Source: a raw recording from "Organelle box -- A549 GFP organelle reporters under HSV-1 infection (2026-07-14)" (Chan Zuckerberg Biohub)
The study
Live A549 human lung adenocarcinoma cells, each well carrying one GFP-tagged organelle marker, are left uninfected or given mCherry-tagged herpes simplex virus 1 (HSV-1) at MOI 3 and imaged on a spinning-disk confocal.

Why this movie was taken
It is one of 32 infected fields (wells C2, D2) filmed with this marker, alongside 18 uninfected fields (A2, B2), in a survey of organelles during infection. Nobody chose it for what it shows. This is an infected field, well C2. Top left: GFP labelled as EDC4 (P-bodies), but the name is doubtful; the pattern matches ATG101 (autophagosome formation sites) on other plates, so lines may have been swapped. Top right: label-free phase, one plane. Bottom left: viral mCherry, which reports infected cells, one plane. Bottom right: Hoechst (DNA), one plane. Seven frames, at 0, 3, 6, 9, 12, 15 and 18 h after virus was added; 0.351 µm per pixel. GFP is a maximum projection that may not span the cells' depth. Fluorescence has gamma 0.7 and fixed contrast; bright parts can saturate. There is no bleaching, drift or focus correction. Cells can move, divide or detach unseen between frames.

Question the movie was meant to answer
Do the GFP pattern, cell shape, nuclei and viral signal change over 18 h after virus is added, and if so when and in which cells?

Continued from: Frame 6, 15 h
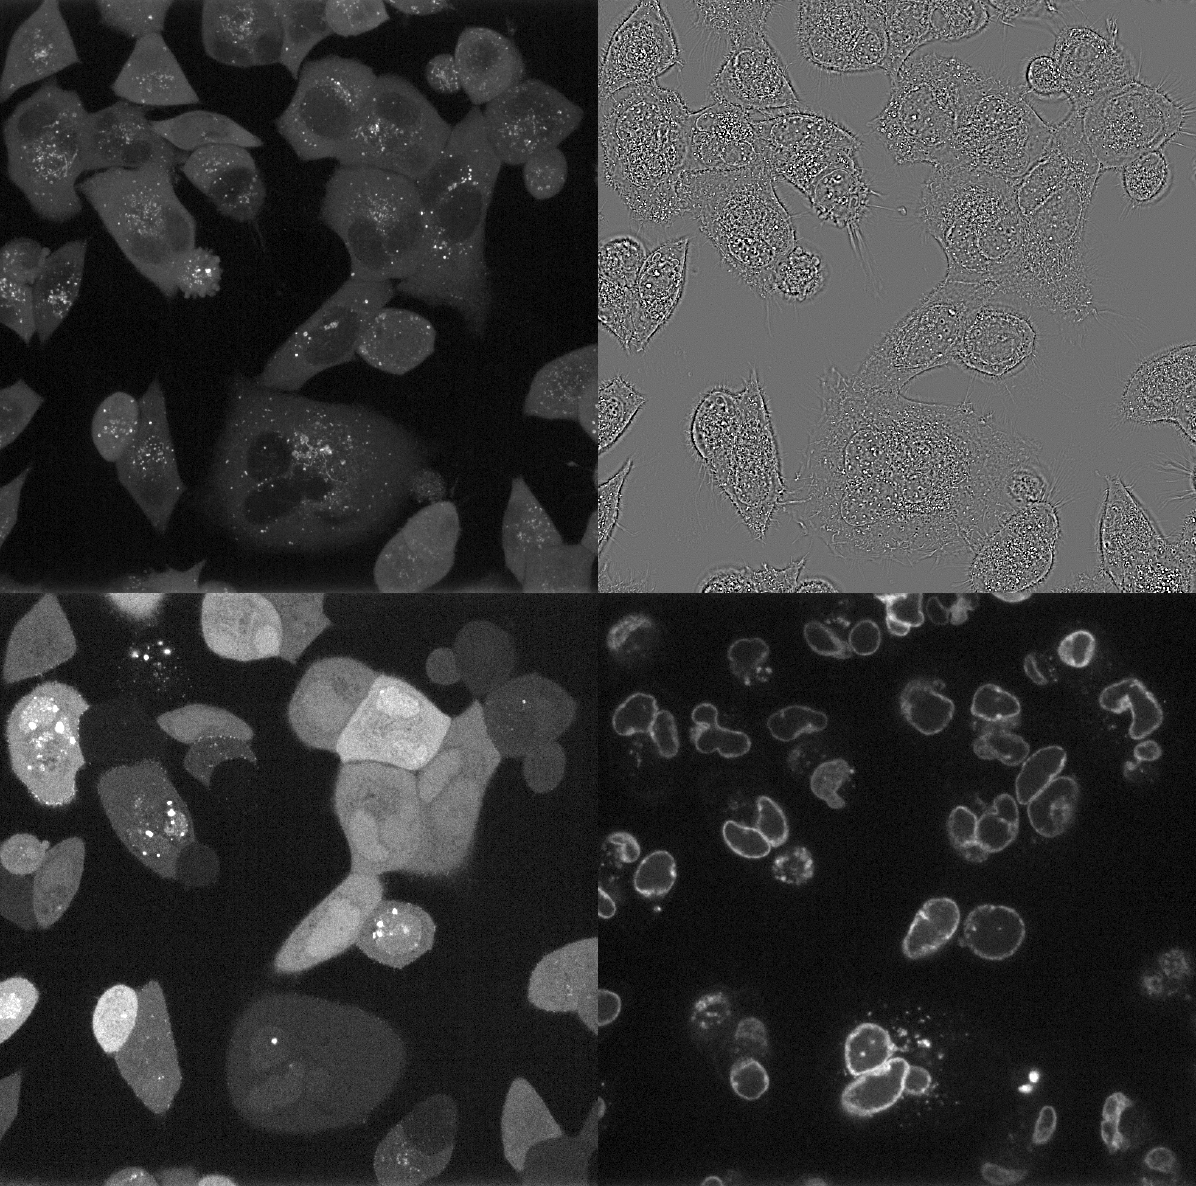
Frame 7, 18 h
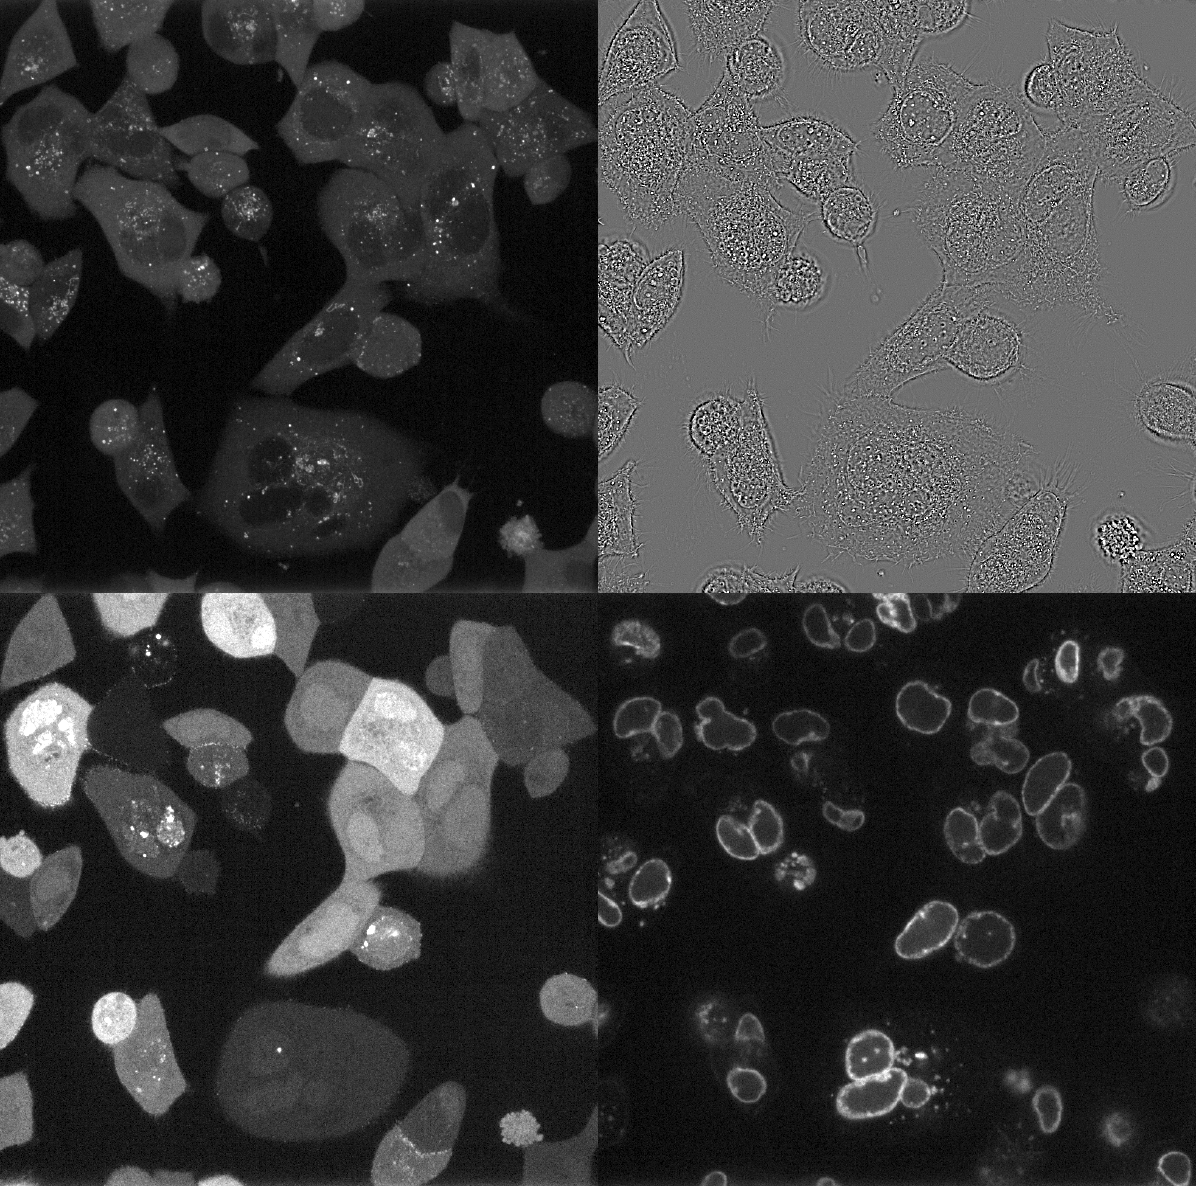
HSV-1 infection is now late in many cells, and viral protein appears at two sites: in nuclei and along cell contacts. In the far-left cell, separate mCherry foci have grown into large blocks over both rim-stained nuclei, and in the cell just below it one nucleus is packed with granules, probably from continued viral assembly. A sharp row of mCherry puncta now lines the contact in the lower-right pair, joining rows that persist beside the upper spindle cell and the far-left cell's neighbour. HSV-1 is known to deliver virions to junctions for cell-to-cell spread (PMC8704881), so these could be particles, though no transfer is shown. The central sheet still holds mostly diffuse, nucleus-enriched mCherry.

Fate still does not track mCherry level. A moderately positive lower-right cell has collapsed into a blebbed body, probably dying, the right-edge cell has rounded, and so has the upper-left cell with foci but little diffuse signal. Yet the bright sheet stays attached and an upper-right cell has re-spread.

A cell beside the far-left one has rimmed chromatin with only dim mCherry, so mCherry level is a poor measure of nuclear takeover. GFP puncta persist but are about a quarter fewer across the field than at 9 h, and have faded in the rounded polygonal cell. Short curled GFP threads appear in the giant and elongated cells; the marker's identity remains unresolved.

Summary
HSV-1 delivers its genome to the nucleus, replicates there and redirects host gene expression. The cells began as a patchy, spread sheet. A few contracted by 3 h and the whole sheet by 6 h, when covered area fell from about 80% to 60%, mostly before detectable viral mCherry; uninfected fields spread instead. At 6 h, a few cells expressed mCherry. The leading polygonal cell had foci over a nucleus whose chromatin lay at the rim, as expected if replication compartments displace host DNA (PMC6832731). About half the cells were positive by 9 h and nearly all by 12 h, while chromatin margination spread. Diffuse mCherry was enriched in the giant cell's nuclei from 9 h and clearly in the central sheet by 15 h, whereas other cells built large nuclear foci. Rows of mCherry puncta lined some contacts from 15 h, possibly virions, though transfer was not shown. Fates diverged: some cells rounded or blebbed, while strongly positive sheet cells and the partly re-spread giant cell stayed attached. GFP puncta persisted in smaller numbers, with perinuclear strands in two cells.

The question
Largely yes. mCherry starts between 3 and 6 h in a few cells, reaches about half by 9 h and nearly all by 12 h, and rimmed nuclei are widespread by 15 to 18 h but rare in uninfected fields. Margination is not strictly tied to mCherry level. Shape changes from 3 h, mainly between 3 and 6 h, and affects mCherry-negative cells. Two further infected fields, one in each infected well, shrank likewise, while three uninfected fields from two wells spread, so exposure to the virus inoculum is the probable trigger; viral replication as such is not shown to be. GFP puncta redistribute in the giant cell and fall by about a quarter across the field from 9 to 18 h, without a matching fall in uninfected fields, though rounding and dimming may hide some. A confirmed marker identity, puncta counts per cell volume and a mock or inactivated inoculum are needed.

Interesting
1. mCherry follows two patterns: bright foci in some cells, strong diffuse signal without foci in the sheet through 18 h. This could reflect assembly stage, cell differences or mixed virus; if the tag is on capsid protein VP26, tagging itself can cause nuclear aggregates (PMC3432071). The pattern is clear, also in two other infected fields; its cause is uncertain. Plaque-purify and sequence the virus, then stain ICP8 and capsid protein.

2. The giant cell shows one large and one small nucleus at 0 h, but two large and one small at 9 h. A faint, out-of-focus Hoechst body beside them at 3 h, and its visible separation from its neighbours at 6 h, make a hidden nucleus likelier than HSV-1-driven fusion. I have low confidence in fusion. Use full-depth imaging every few minutes with a membrane label and mixed-colour cells.

3. Curved GFP strands surround nuclei in the polygonal cell at 9 h and the giant cell at 12 h, are gone from around those nuclei one frame later, and leave or give way to short curled threads in the giant and elongated cells at 18 h. Similar long strands were not evident in the uninfected frames compared. They may mark remodelled membranes, favouring ATG101 weakly over EDC4. Their presence is clear, their identity unknown. Genotype the line, co-stain ER, nuclear envelope and EDC4, and inhibit ULK1.

